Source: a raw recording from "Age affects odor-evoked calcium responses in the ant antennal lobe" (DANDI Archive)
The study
The authors image calcium throughout the antennal lobe of living clonal raider ants (Ooceraea biroi) during odour stimulation, to ask whether odour coding differs between nurse-like ants about two weeks old and forager-like ants about two months old. The collection covers five general odorants and two alarm pheromones at 3% or 48% in paraffin oil, plus solvent.

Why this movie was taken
It is one trial of many, not chosen for what it shows. A 60-day-old worker (line B; ie1-DsRed, ObirOrco-QF2, 15xQUAS-GCaMP6s) is given 48% 4-methyl-3-heptanone, an alarm pheromone, triggered from 2.4 to 7.4 s. GCaMP6s reports calcium in Orco-positive olfactory sensory axons in the glomeruli. Right lobe, two-photon; up is lateral, right is anterior. Top row: mean of 4 planes 25-70 µm deep; bottom: 4 planes 85-130 µm. Left: fluorescence; right: dF/F against the first 3 volumes (dark grey no change, brighter a rise, black a fall). 40 volumes, 1.21 s apart, 0 to 47.18 s; 0.385 µm per pixel. Only 8 of 33 planes are used, so some glomeruli are missed. Planes are aligned in x and y only: depth shifts can cause flicker or mottling, and bleaching slow dimming.

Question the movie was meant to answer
Does calcium in this older ant's antennal lobe change around the pheromone stimulus, and if so where, when and for how long?

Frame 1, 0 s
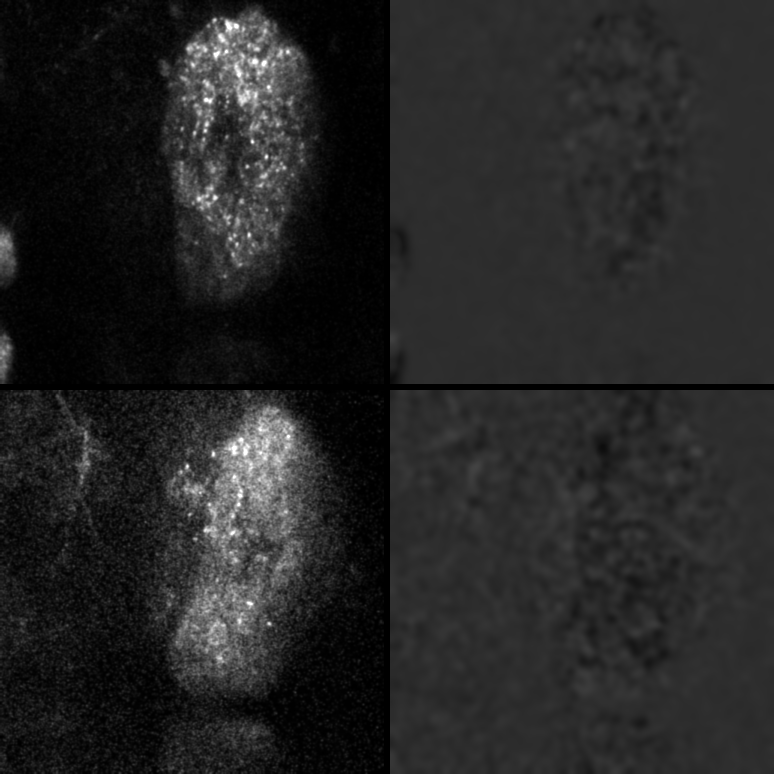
The olfactory sensory axons filling this ant's right antennal lobe are at rest, before any odour is triggered. Each axon carries spikes from a neuron in the antenna, where an odorant receptor paired with the co-receptor Orco forms an odour-gated cation channel. In insects generally, axons sharing a receptor converge on one glomerulus, where they synapse onto projection neurons and local interneurons. Spikes reaching the terminals open voltage-gated calcium channels, so GCaMP6s here reports the presynaptic input to the lobe rather than its output.

Labelled axons pack the elongated lobe in both depth ranges, with bright puncta that are probably varicosities or terminals rich in indicator. The darker core in the shallow planes is probably neuropil with few labelled terminals. Brightness at rest mixes GCaMP level, axon density and resting calcium, so it does not show which glomeruli are active. The dF/F maps are near zero with faint mottling and no glomerulus-sized rise; this volume also belongs to the baseline.

The experiment asks which inputs a concentrated alarm pheromone recruits in a forager-aged worker. Earlier work in this species found that alarm pheromones activate only a few glomeruli, so a response may be local, or missed between the sampled planes.

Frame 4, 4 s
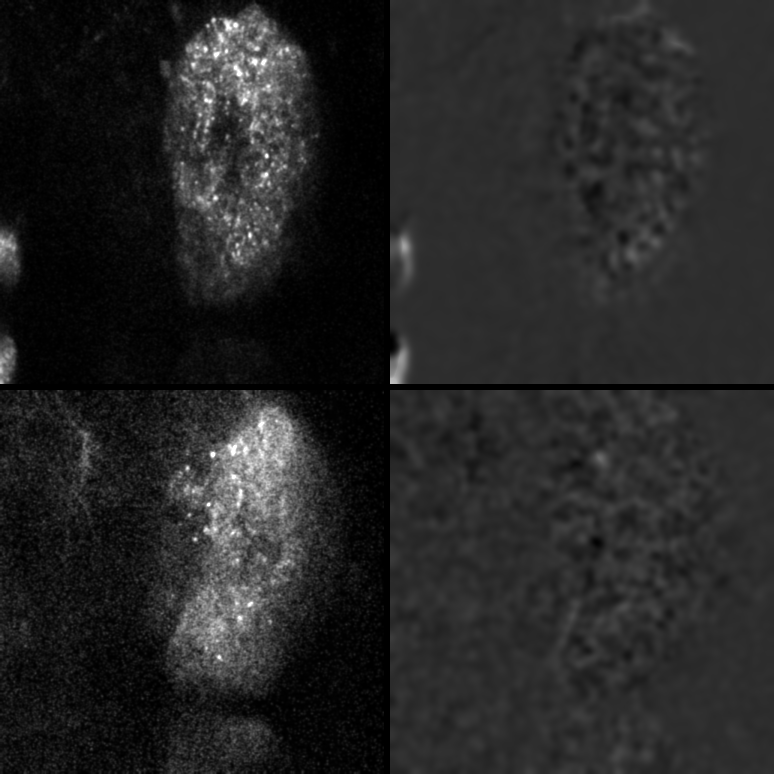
The olfactory axons show no convincing odour response yet, although the trigger came about 1.2 s before this volume. No glomerulus has brightened as a unit. The dF/F map of the shallow lobe has become coarser, with light and dark grains side by side, most clearly toward its medial end, as expected if bright varicosities shift slightly. Tissue movement is well supported: the bodies posterior to the lobe now have bright anterior rims, one beside a dark patch, and the thin process near the deep lobe has changed in visibility.

A small deep spot in the lateral part of the lobe is brighter than at the start, but it was already visible in the volume at the trigger, which belongs to the baseline, so a varicosity moving into focus is likelier than pheromone input.

The odour must still reach the antenna, open receptor channels and drive spikes, so a delay is plausible. The ant may have stirred, but whether the odour caused this cannot be told.

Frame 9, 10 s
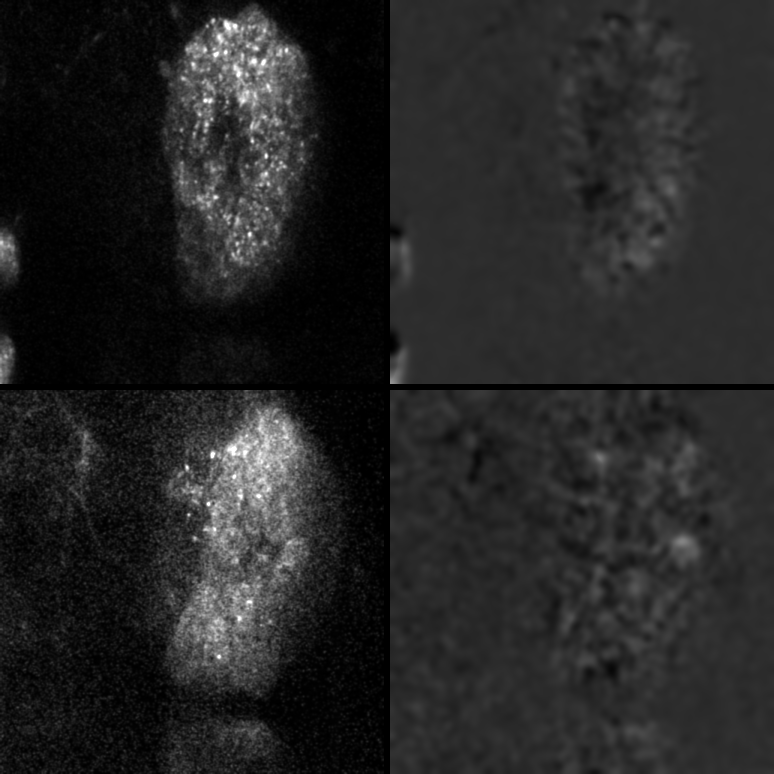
A compact group of olfactory axons at the anterior edge of the deep lobe, about midway along its lateral-medial axis, is probably responding to the pheromone. A rounded, glomerulus-sized patch is faintly raised by about 7 s, clear at 8 s and stronger at 10 s, and its fluorescence is also higher than at 4 s. Steady growth in one place fits calcium entering the terminals of axons that share a receptor.

The rise continues past the end of the trigger at 7.4 s. Lingering odour, continued firing, slow calcium clearance and the slow kinetics of GCaMP6s could all contribute, and this movie cannot separate them.

A depth shift remains possible, since the shallow lobe is now slightly brighter anteriorly and darker posteriorly, as a small tilt would produce. Weaker deep patches, one lateral to the main one and one posterior-medial to it, are less certain. Most of the sampled lobe shows no comparable rise, so the input looks sparse.

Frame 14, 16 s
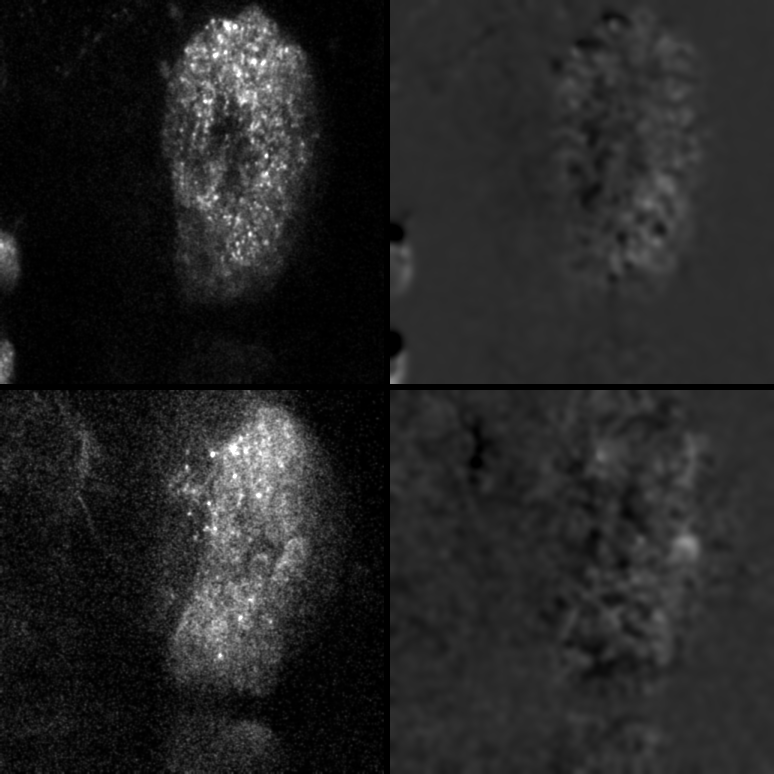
The axons at the anterior edge of the deep lobe are still gaining signal at 16 s, more than 8 s after the trigger ended. Their rise goes from about 29% at 10 s to roughly 40% at 15-16 s, in one fixed patch about 8 µm across, while their fluorescence outlines a bright oval, probably one glomerulus. If this is calcium, the terminals are still being driven harder than they can clear it. GCaMP6s typically decays over a second or a few after brief firing, so indicator kinetics alone are unlikely to explain a late climb; lingering pheromone or prolonged receptor firing could. In Camponotus ants, some antennal-lobe output neurons also keep a prolonged calcium response after the odour ends (PMC2841603).

Tissue displacement remains a rival. The bodies posterior to the lobe show larger dark gaps beside their bright rims, and the thin process has dimmed further against baseline. But the first clear shift of the tissue, at about 4 s, came before the patch rose, and the fine texture of the rest of the deep lobe hardly changes while the patch climbs, so a glomerulus simply drifting into focus fits less well.

The rest of the anterior margin, including a weak patch lateral to the main one, is raised by about 10-15% without a stable glomerular outline, as the shallow tilt pattern would also produce. The weak posterior-medial patch is no stronger and was probably mottling. The lateral spot comes and goes beside bright varicosities, so it remains doubtful.

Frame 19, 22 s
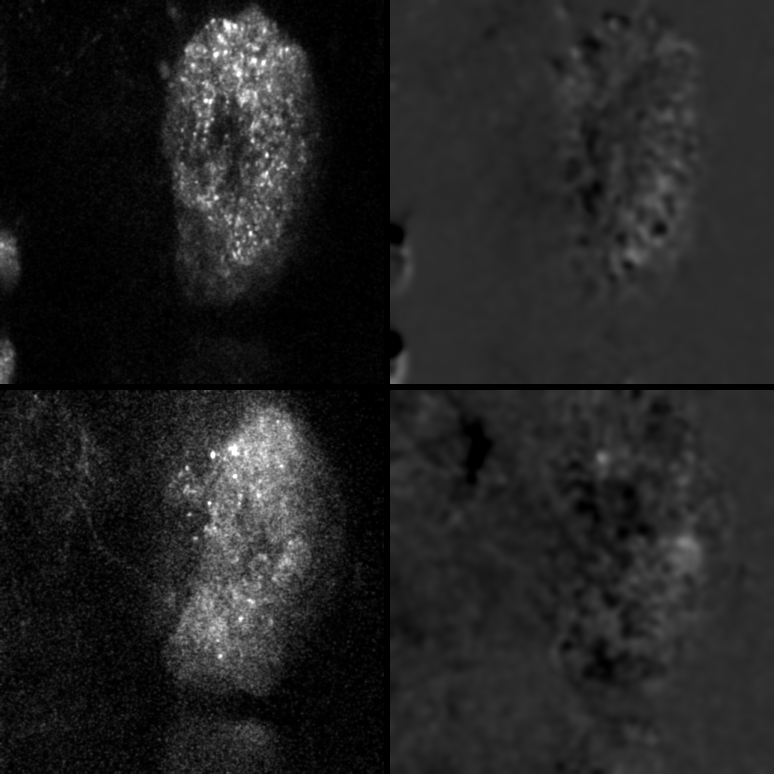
The axons at the anterior edge of the deep lobe still hold most of their raised signal at 22 s, almost 15 s after the trigger ended. The patch peaks again near 40% at 18 s and is slightly lower, about 31-35%, from 19 s onward, with its oval outline still readable in fluorescence. Calcium may be starting to clear, but the tissue around the patch dims by a few percent over the same seconds, so its contrast with its neighbours has barely changed.

Slow tissue drift is a competing explanation. The thin process posterior to the lobe has lost most of its original segment while a finer stretch reaching toward the lobe has appeared, as if a different depth were being sampled. The deep lobe has also darkened in grainy patches centrally and at its medial end, by about 15% at 22 s, while its anterior side is faintly raised, matching the shallow tilt. Local interneurons could lower terminal calcium by presynaptic inhibition, but drift plus bleaching explains this uneven darkening more simply.

The lateral spot is now punctum-sized, favouring a varicosity over a glomerulus.

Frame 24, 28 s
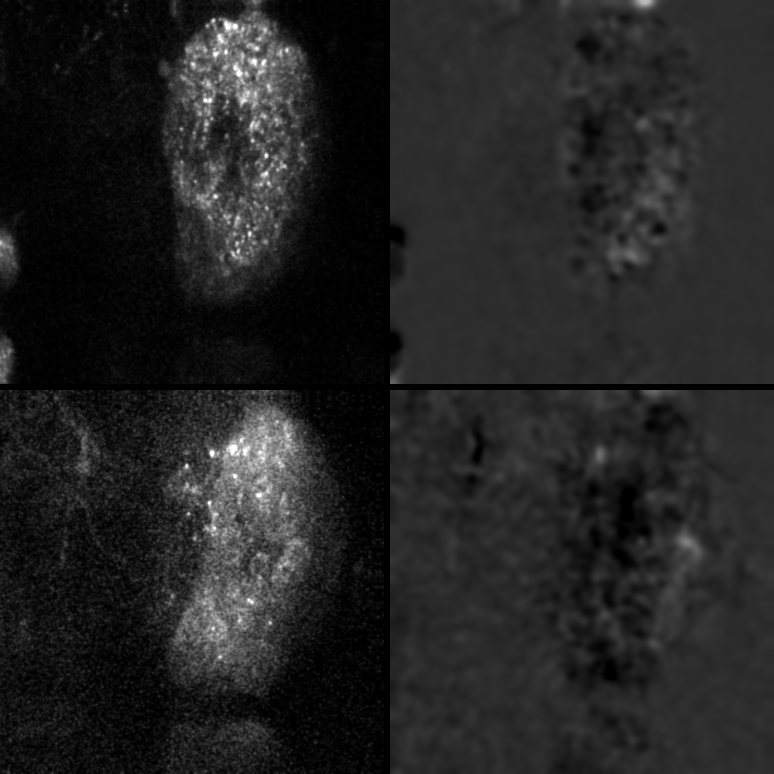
The axons at the anterior edge of the deep lobe are probably losing their raised signal, about 20 s after the trigger ended. Their patch slides from about 30% at 22-23 s to 23% at 27-28 s, from a peak near 40%. It stands out as bright and round at 23 s mainly because the deep lobe around it darkens in that step. From 24 s it loses its round outline in the change map, and by 28 s a smaller wedge remains, with a faint streak running medially along the lobe margin. Falling calcium, as receptor drive ends and terminals extrude it, could produce this.

Renewed tissue movement weakens that reading. The bodies posterior to the lobe lose their bright anterior rims, a bright structure appears abruptly just beyond the lobe's lateral tip at 27 s, clearest in the shallow planes, and the thin process regains some of its original segment by 28 s. The sampled depth has therefore shifted again, and a glomerulus leaving focus would also fade. The edge-hugging streak suggests displacement too. Against this, the oval outline of the glomerulus can still be made out in fluorescence at 28 s.

The central deep lobe stays dark, about 20% below its start, so the tissue has not simply returned to its starting position; bleaching may add to this.

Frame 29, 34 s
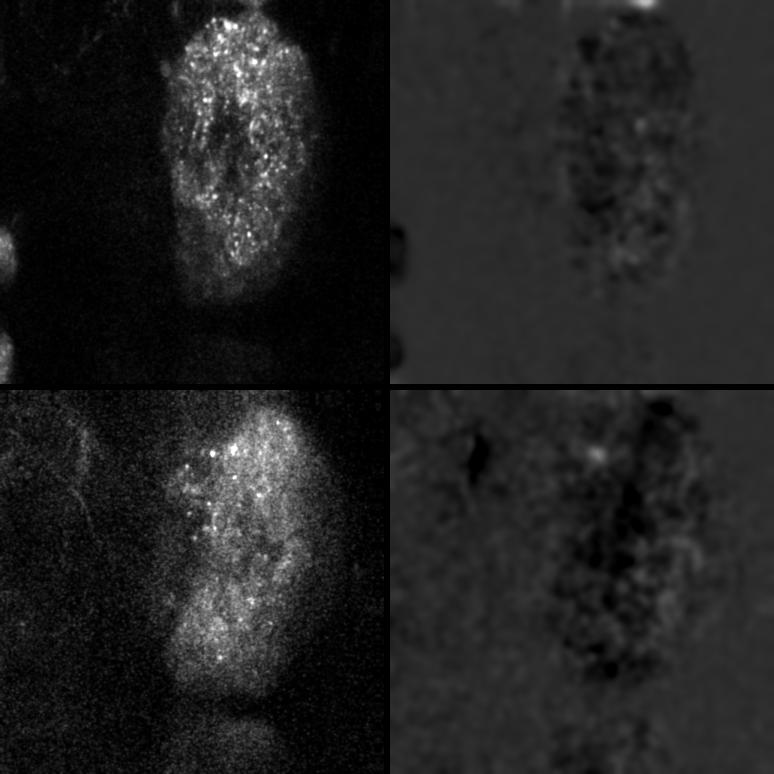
The axons at the anterior edge of the deep lobe have lost most of their raised signal by 34 s, nearly 27 s after the trigger ended. Their patch looks broader in the change map at 29 s than at 28 s, but it is fainter: the rise stays near 20% from 29 to 31 s, about half its peak, then drops to about 8% by 33-34 s, leaving only a thin arc.

A real drop in terminal calcium is now somewhat better supported. The thin process posterior to the lobe has dimmed against baseline again and shows its finer stretch, much as at 22 s, when the patch was still raised, so a similar apparent depth now gives a weaker signal. The outline of the glomerulus also remains faintly visible in fluorescence, so it has not simply left the sampled planes. The match is imperfect, because the dark gaps beside the posterior bodies have shrunk by 34 s, so drift could still account for some of the loss.

The deep lobe's central darkening persists, and the shallow lobe is more evenly dim, consistent with bleaching plus drift. The lateral spot is steadier, but it has been raised on and off since 4 s, before the anterior glomerulus responded, and it stays punctum-sized, so it does not read as pheromone input.

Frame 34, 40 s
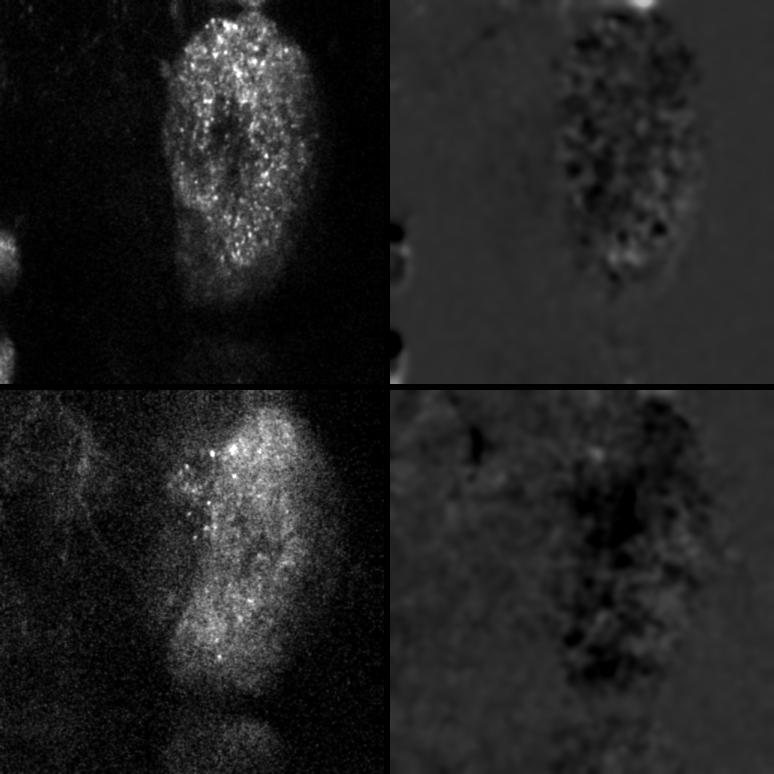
The olfactory axons at the anterior edge of the deep lobe have nearly returned to baseline by 40 s, about 33 s after the trigger ended. Their patch is briefly broader at 35 s, then breaks into a faint, mottled band that no longer stands out as a glomerulus.

A real fall in terminal calcium is better supported here. The bodies posterior to the lobe regain bright anterior rims and dark gaps by 40 s, much as when the patch was strong, yet the patch does not recover with them. If those bodies track the lobe's depth, displacement alone would have brought it back. The match is still imperfect: more fine fibres posterior to the deep lobe have come into view, so the sampled depth differs there.

The central and medial deep lobe remains dark and grainy, as bleaching plus movement would produce. The lateral spot, which I called steadier at 34 s, almost vanishes at 39 s, again favouring a varicosity shifting in focus.

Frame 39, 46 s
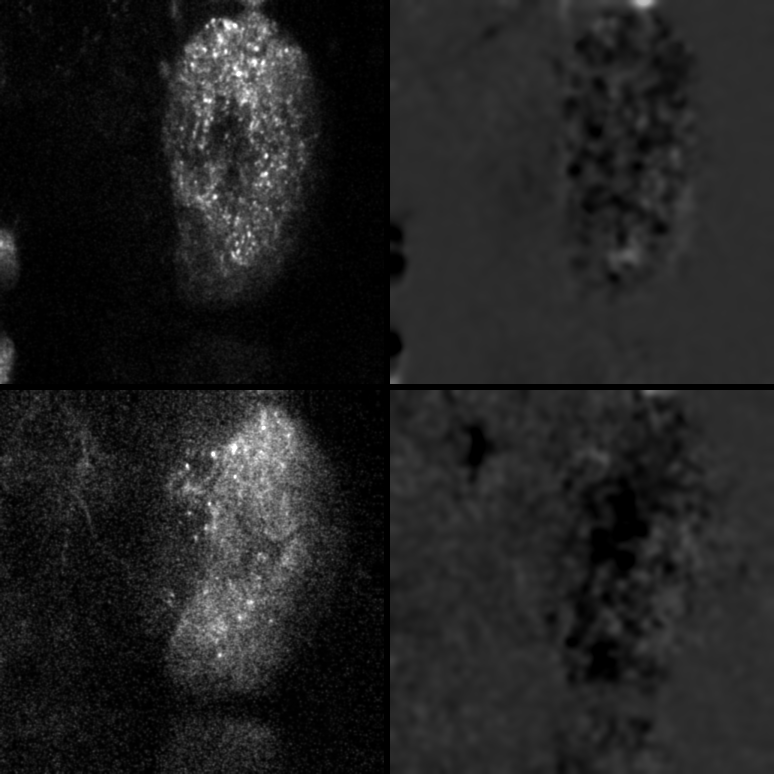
The olfactory axons at the anterior edge of the deep lobe stay near baseline through 46 s, between about -1% and 6%, with only a diffuse, faint lightening and no rounded patch. Their terminals have probably cleared most of the extra calcium, and nothing suggests a second bout of input almost 39 s after the trigger ended.

The tissue is still moving: the bright material beyond the lobe's lateral tip, present since 27 s, brightens at 45 s, and the bodies posterior to the lobe change their dark gaps again. The lateral spot strengthens at 42-44 s and nearly vanishes at 45 s, so a shifting varicosity remains likelier than pheromone input. Central and medial darkening persists, consistent with displacement plus bleaching, though reduced calcium cannot be excluded.

Overall, this trial supports one probable glomerular response, rising from 6-7 s, highest at about 15-18 s, down to half its peak by about 29-30 s and back near baseline by 36 s. Another trial of the same odour in this ant shows a stronger rise at the matching place, which makes a pheromone response likely. Without a solvent trial here, and with drift, its exact duration remains provisional.

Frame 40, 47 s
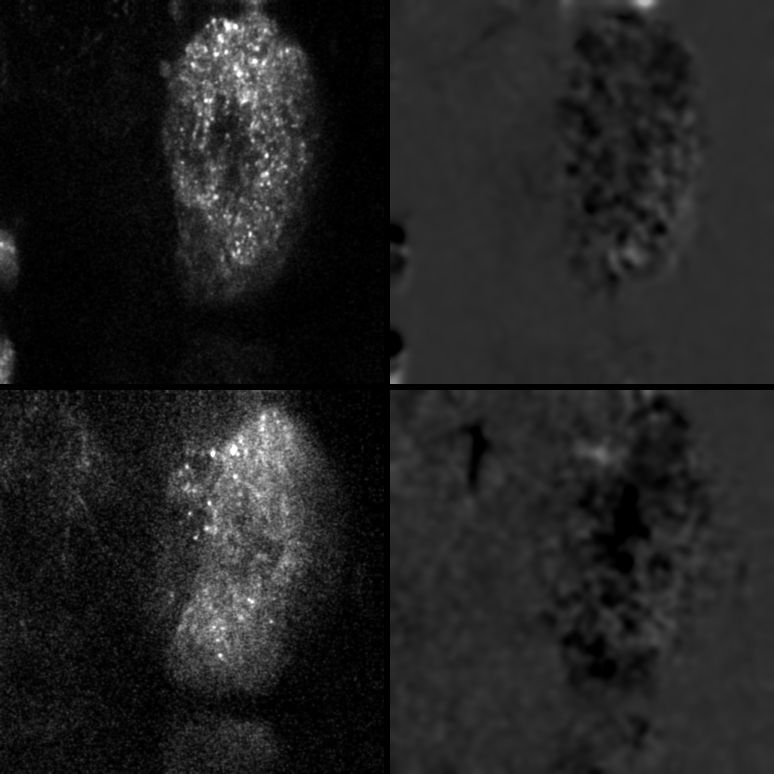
The olfactory axons at the anterior edge of the deep lobe remain near baseline in this last volume, almost 40 s after the trigger ended. No rounded patch returns there, so their terminals show no sign of renewed pheromone input.

What changes in this single 1.2 s step is mostly explained by tissue movement. The lateral spot brightens again as the bright varicosities beside it change in intensity, the thin process posterior to the lobe loses a longer stretch of signal, and the central dark area changes shape. Calcium in one set of terminals would not alter all of these together, whereas a small depth shift would. The lateral spot's repeated swings still argue against a late odour response.

Persistent darkening in the central and medial deep lobe still fits displacement plus bleaching better than inhibition of particular glomeruli. The one probable response, at the anterior edge, has ended within this recording, although drift leaves its exact offset uncertain.

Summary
In this ant's right antennal lobe, GCaMP6s reports calcium in Orco-positive olfactory axons, so the movie shows sensory input to the lobe, not its output. In insects generally, axons sharing a receptor converge on one glomerulus, so a localised rise suggests that one receptor channel is being driven.

At 0 s the lobe is at rest. No convincing response is present at 4 s, after the 2.4 s trigger. One rounded group of axons about 8 µm across, probably one glomerulus at the anterior edge of the deep lobe, is faintly raised by 6-7 s and by about 29% at 10 s. It keeps climbing after the trigger ends, to about 40% at 15-18 s, then declines to half that by 29-30 s and is near baseline from 36 to 47 s. Terminal calcium probably rose and was then cleared.

Tissue movement begins by 4 s and recurs throughout, with a further step at 27 s, so part of this time course may reflect changing depth. The central and medial deep lobe darkens gradually from about 8-15 s to roughly 20% below its start, probably through displacement and bleaching.

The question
Yes, probably, in one sampled glomerulus, midway along the anterior edge of the deep lobe. The rise begins 4-5 s after the trigger, peaks 8-11 s after it ends and falls to half about 22 s after it ends, with the exact offset blurred by drift. Frames at 0 and 4 s show no response, 10 s the clear patch, 16 s near its peak, 28 s its shrinking remnant, and 40 and 47 s its loss.

The best evidence is steady growth in one place after the first tissue shift, while the texture of the surrounding lobe hardly changed. At 40 s the posterior bodies resemble their earlier state and the glomerulus can still be outlined, yet the signal does not return. In another trial of the same odour in this ant, a glomerulus at the matching place rises to about 80%, starting at 4-6 s and outlasting the trigger; in a trial with 48% ethylpyrazine nothing rises there. This makes a pheromone response likely, though one repeat and one other odorant are few, and no solvent trial was compared. The shallow lobe shows no convincing glomerular response, and unsampled planes may hide others.

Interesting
1. The responding axons keep gaining signal for about 8 s after the trigger ends, longer than GCaMP6s kinetics alone would usually explain, and the stronger repeat in this ant is also sustained. Lingering odour or prolonged receptor firing could sustain them. In Camponotus ants, some antennal-lobe output neurons also show prolonged responses (PMC2841603). Confidence is moderate. Measuring odour at the antenna while recording from sensilla, with repeated pulses and concentrations, would separate these.

2. The same odour at the same concentration drives this glomerulus about half as strongly here as in the other trial of this ant. Receptor adaptation, a different dose reaching the antenna, or a different depth within the glomerulus could explain it. Confidence is high for the difference but low for any cause. Repeated pulses at known intervals, with odour measured at the antenna and every plane of the glomerulus imaged, would test it.

3. Tissue around the lobe shifts by 4 s, soon after the trigger. The ant may be making an alarm-related movement, or simply stirring. The shallow lobe also shifts at about 4-5 s in this ant's ethylpyrazine trial, which argues against a pheromone-specific movement; a reaction to odour onset or airflow is possible. Confidence is high for movement but low for an odour cause. Filming the body and antennae during randomised pheromone and solvent trials, with full-volume motion correction, would test it.

